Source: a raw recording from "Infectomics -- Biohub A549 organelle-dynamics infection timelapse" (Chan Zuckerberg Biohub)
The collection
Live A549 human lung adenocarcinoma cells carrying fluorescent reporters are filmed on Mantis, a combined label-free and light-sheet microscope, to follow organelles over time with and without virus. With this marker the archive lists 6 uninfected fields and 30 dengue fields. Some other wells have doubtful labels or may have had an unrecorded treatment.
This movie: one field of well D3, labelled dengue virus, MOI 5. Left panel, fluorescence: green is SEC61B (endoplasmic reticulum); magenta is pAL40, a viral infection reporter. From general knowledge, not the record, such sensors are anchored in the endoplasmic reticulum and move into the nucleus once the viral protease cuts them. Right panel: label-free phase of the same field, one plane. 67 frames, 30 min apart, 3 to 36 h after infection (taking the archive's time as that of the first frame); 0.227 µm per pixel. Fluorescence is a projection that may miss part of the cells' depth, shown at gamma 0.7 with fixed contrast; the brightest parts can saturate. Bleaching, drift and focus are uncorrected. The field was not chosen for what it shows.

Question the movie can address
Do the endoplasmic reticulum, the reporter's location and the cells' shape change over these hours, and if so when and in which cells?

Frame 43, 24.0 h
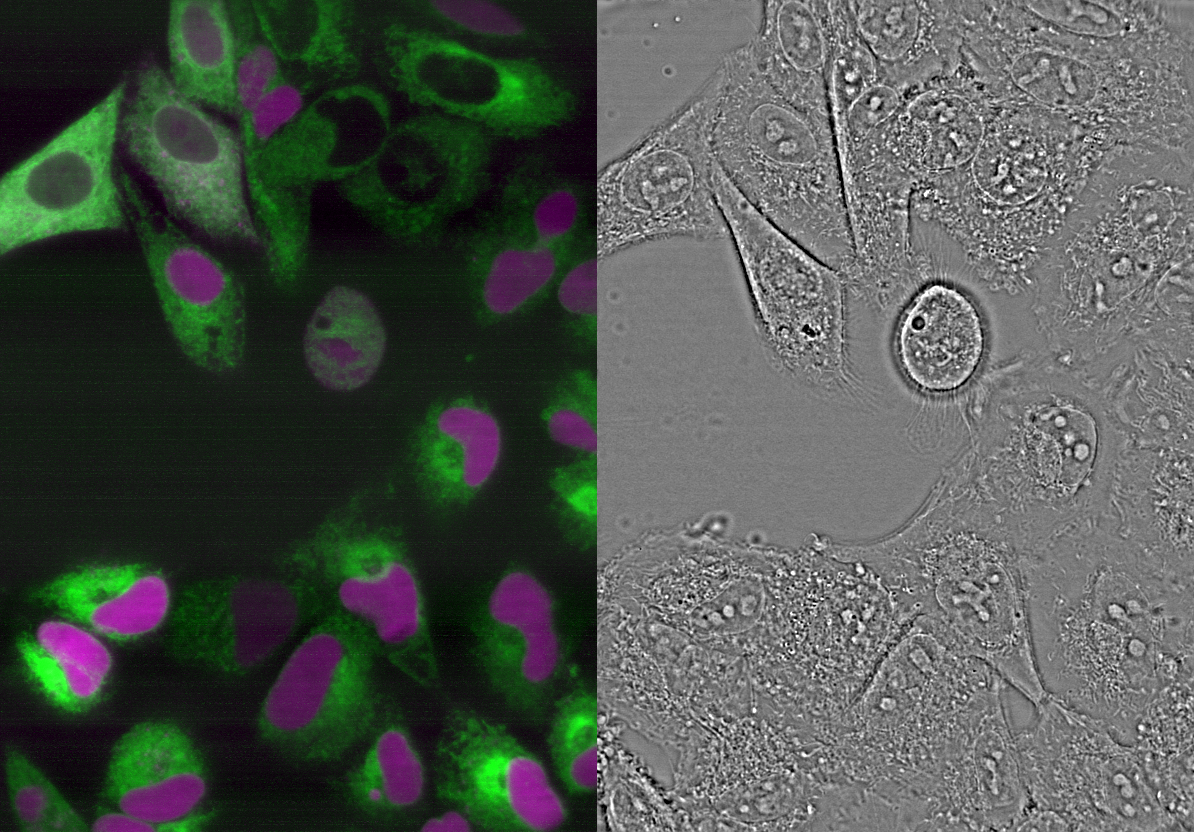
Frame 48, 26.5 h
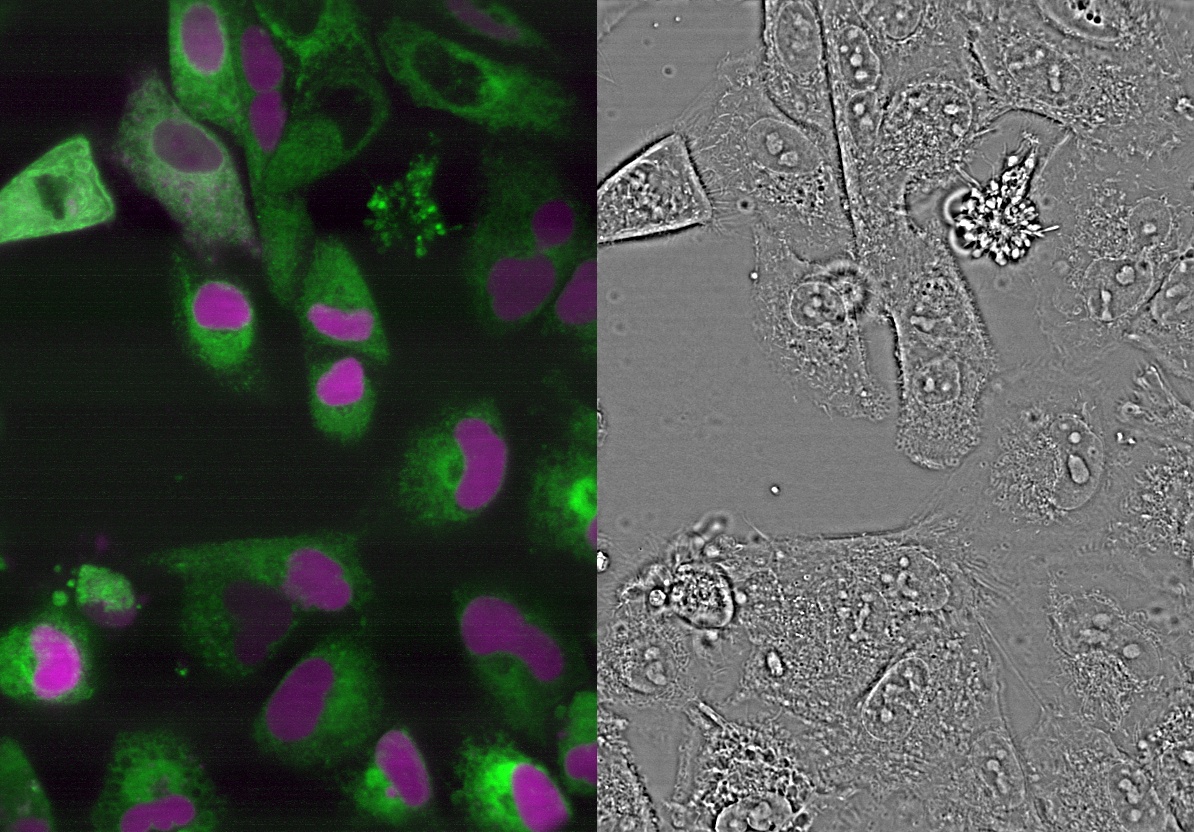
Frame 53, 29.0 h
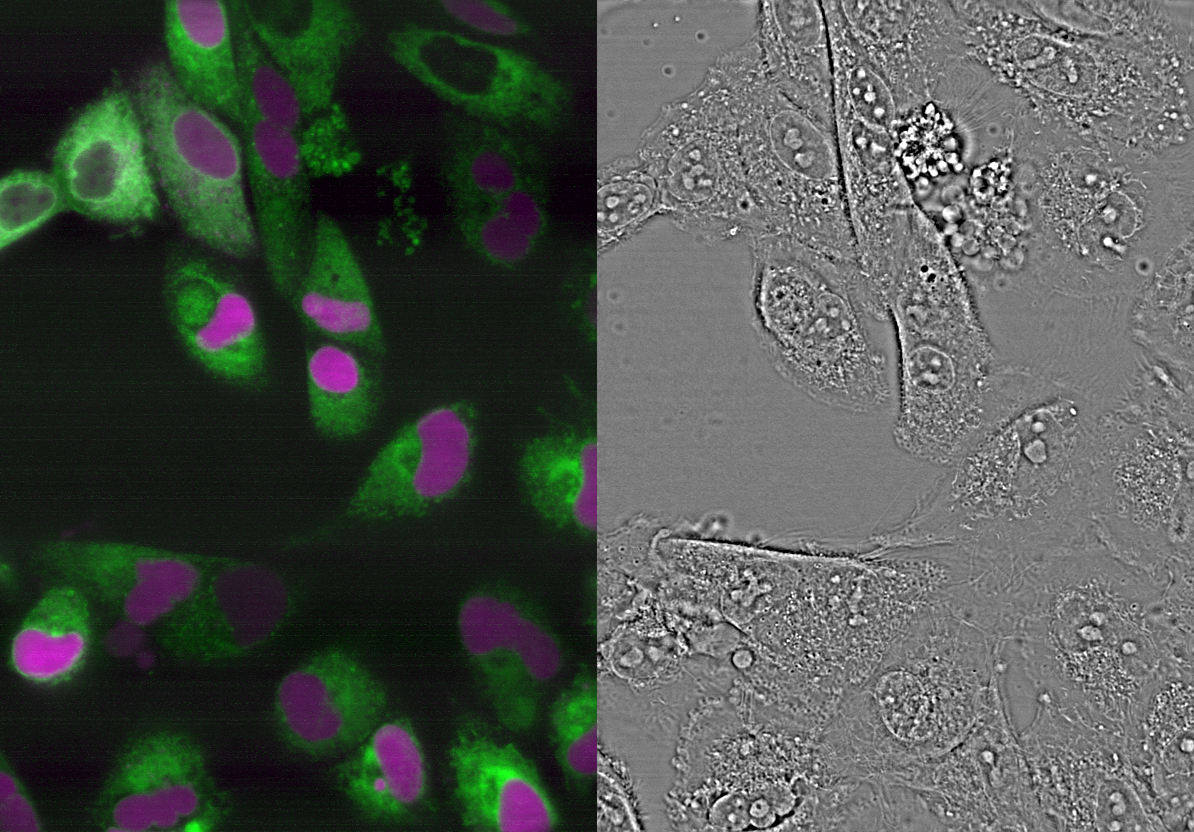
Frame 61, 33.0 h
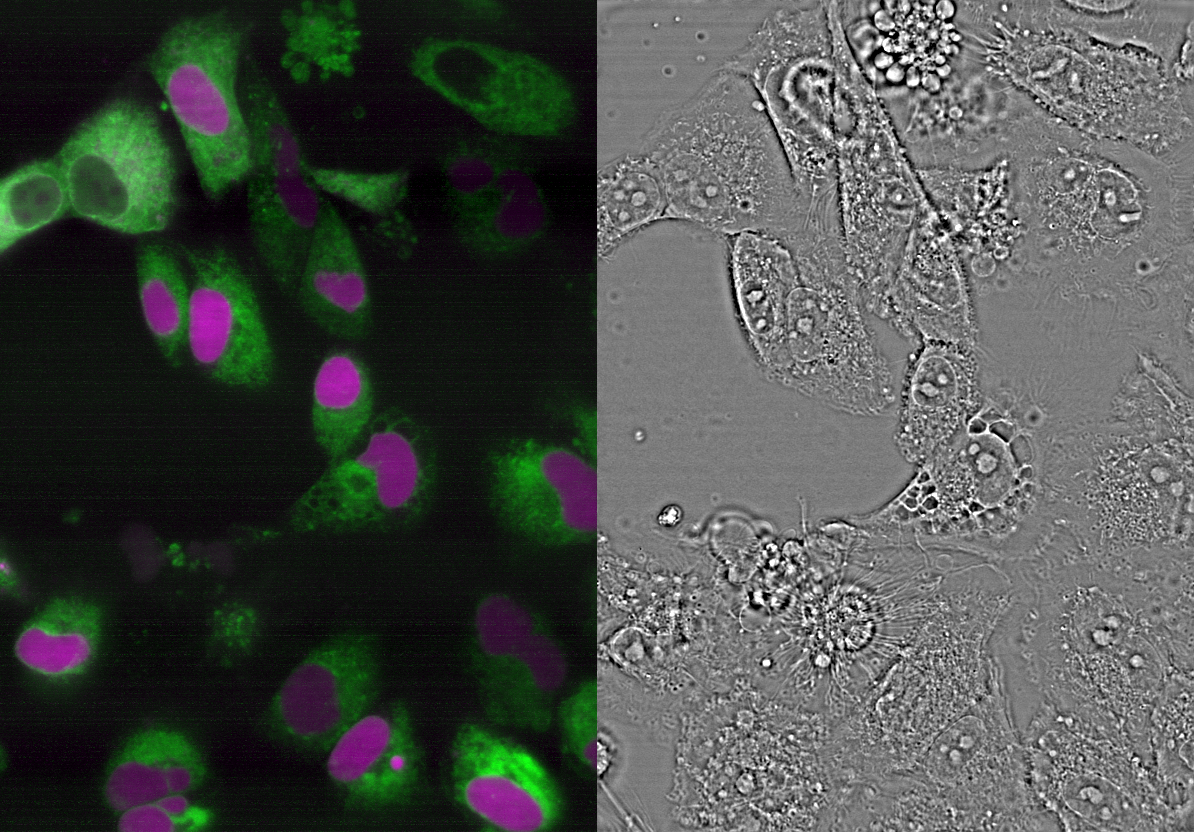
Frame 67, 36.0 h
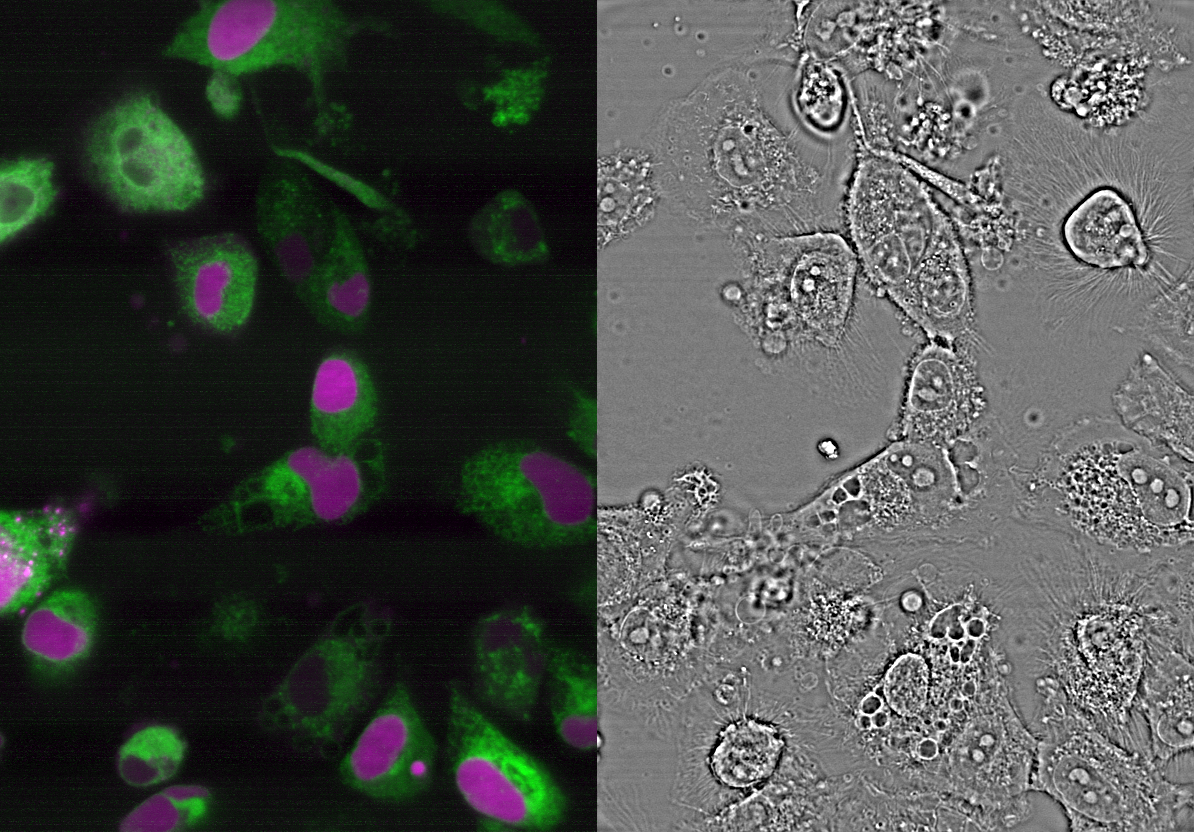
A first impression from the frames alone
An apparently nucleus-free cytoplasmic process invades the space left by dead cells, collapses, then becomes a taut strand. Seen: a small patch rich in both SEC61B and pAL40 appears at 30 h beside corpses. It widens into a fan by 32-33 h, is joined by a thin thread to the tapered trio cell at 34 h, crumples into a bleb-like clump at 35 h and is a straight strand at 36 h. No nucleus is visible in it. Its mixed signal resembles the trio's cytoplasm more than that of the green-dominant binucleate cell. Inference: a long arm of the trio's middle cell, or a nearly severed cytoplast, spreads where neighbours died and keeps contractility away from the nucleus. The notes do not explain this structure.

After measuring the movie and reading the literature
Infected cell's nucleus-free arm fans, collapses and re-tightens
In one field, after neighbours died, a nucleus-free arm that most likely belongs to one reporter-positive lung cell spread into the gap, thinned to a thread as the cell body moved away, crumpled and then became a straight strand.

What cannot be tested comes first: there is no membrane or DNA label, the first three hours of the arm's attachment lie behind another cell, and one event cannot show cause.

The structure is real. About an hour after a neighbour is seen blebbed apart (29 h), a granular patch carrying both markers emerges beside a binucleate cell (30 h). It spreads into a flat sheet of about 250-280 um2, narrows onto a thread by 34-34.5 h, collapses to a 13-18 um clump at 35-35.5 h and is a 36 um strand at 36 h. No nucleus is visible in any of 13 frames.

It most likely belongs to the middle trio cell. With pixels chosen by the green channel alone, its reporter-to-ER ratio is within about 0.04 of that cell in 4 of 4 frames from 31 to 32.5 h, and 3 to 8 times that of the overlying binucleate cell in 9 of 9. A thread joins it to the trio cell's tip at 33.5-34 h. The simple reading is an exploratory arm that became a stranded tail when the cell body moved about 27 um away. At 35-35.5 h no fluorescent bridge is measurable, although phase shows a fine line and the strand later realigns with the same apex; complete severing therefore remains possible at 25-30%.

I first measured the arm's reporter ratio as constant while the cell's halved. That mask was biased. Remeasured, the arm falls from 0.32 to 0.19 and the cell from 0.28 to 0.11. The gap is clear in 4 of 4 frames from 34.5 h, touches at 34 h and is absent at 33.5 h against a green-matched cell. Offset-free slopes agree only from 35 h. Reduced exchange through the neck would fit, but so would thickness or debris effects.

Well D4 has one arm with the same mechanical sequence, without reporter retention. No tethered fan was seen in sampled frames of D2 or uninfected C2, though one C2 cell has a long tail. Two arms do not link this to dengue.

Could processing make it? The appearance, collapse and strand are seen independently in phase and both fluorescence channels, so no. The projection could hide a thin or out-of-depth neck at 35-35.5 h, mix overlapping cells, and alter ratios in thin regions; half-hour sampling misses the moment of collapse. Protrusion into a dying neighbour's place and tethers behind moving cells are known; what remains is a well-documented case.

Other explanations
1. Fully severed cytoplast for at least f65-66 (25-30%). For: no fluorescent bridge there; slower reporter loss. Against: phase line at f65-66; strand and faint thread realign with the same apex at f67. The phase line could itself be a retraction fibre or the neighbour's edge.
2. Part of the binucleate cell (<5%): ratio 3-8 times too high, 9 of 9 frames.
3. Corpse fragment (<5%): spreads as a flat sheet after the deaths and has a higher ratio than the sampled corpse, 11 of 11 frames.
4. Separate small cell, or upper trio cell (5-8%): no nucleus in 13 frames; thread leads to the middle cell.
5. Slower loss of ratio is a measurement effect (about 45%). For: offset-free slopes of reporter on ER are alike at f60-64 (arm 0.15, 0.17, 0.15, 0.15, 0.12; cell 0.22, 0.18, 0.13, 0.11, 0.11); the green-matched cell at f62 (0.220) equals the arm (0.213); thread-and-fan ridge samples at f63 are mostly 0.10-0.18; a cell disc is 0.223 at f62; no retention in D4. Against: green-matched ratios separate without interval overlap in 4 of 4 frames f64-67, and slopes separate at f65-67 (0.29/0.15, 0.17/0.11, 0.19/0.08).
6. Dengue causes it: untested.

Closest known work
Nearest, opened: PMC7810754 (passages): neighbours of apoptotic MDCK cells extend basal lamellipodia into the extrusion site, also crawling in at low packing. Same: protrusion into a dying neighbour's place. Left as new: only the later history here (arm stranded on a thread, crumpled, re-straightened) in an infected A549 culture.
PMC11473597 (passages): retraction fibres and migrasomes at the rear of migrating cells. Same: tethers left behind. Different: vesicles of 0.5-3 um against a 13-36 um ER-filled structure.
PMC9640912 (passages): ER-anchored dengue protease reporter FlavER. Same sensor logic; different construct and cells; passages read do not treat remote arms.
PMC12341899 (passages): enucleated Amoeba proteus move; made by micromanipulation.
Abstract only: PMC5206284 (lamellipodial fragments), PMC9440750 (ER diffusion barrier in dividing neural progenitors).

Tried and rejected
Fan masks conditioned on reporter ratio bias the arm's ratio upward; replaced by a green-only mask with block-bootstrap intervals and a green-matched cell. The earlier statement that the arm's ratio stays constant is withdrawn. The automatic mask failed at f55. Distant cell zones at f64-67 were excluded because a whitish debris blob raises their ratio. The ratio rise along the f67 strand is not used. D4 body values at f22-31 come from the frame edge and an overlapping neighbour; the later D4 fan, clear of it, reads 0.06-0.11 at f37-48, but its body is not measured then. Searches found no report of the whole sequence; they were limited to titles and abstracts.

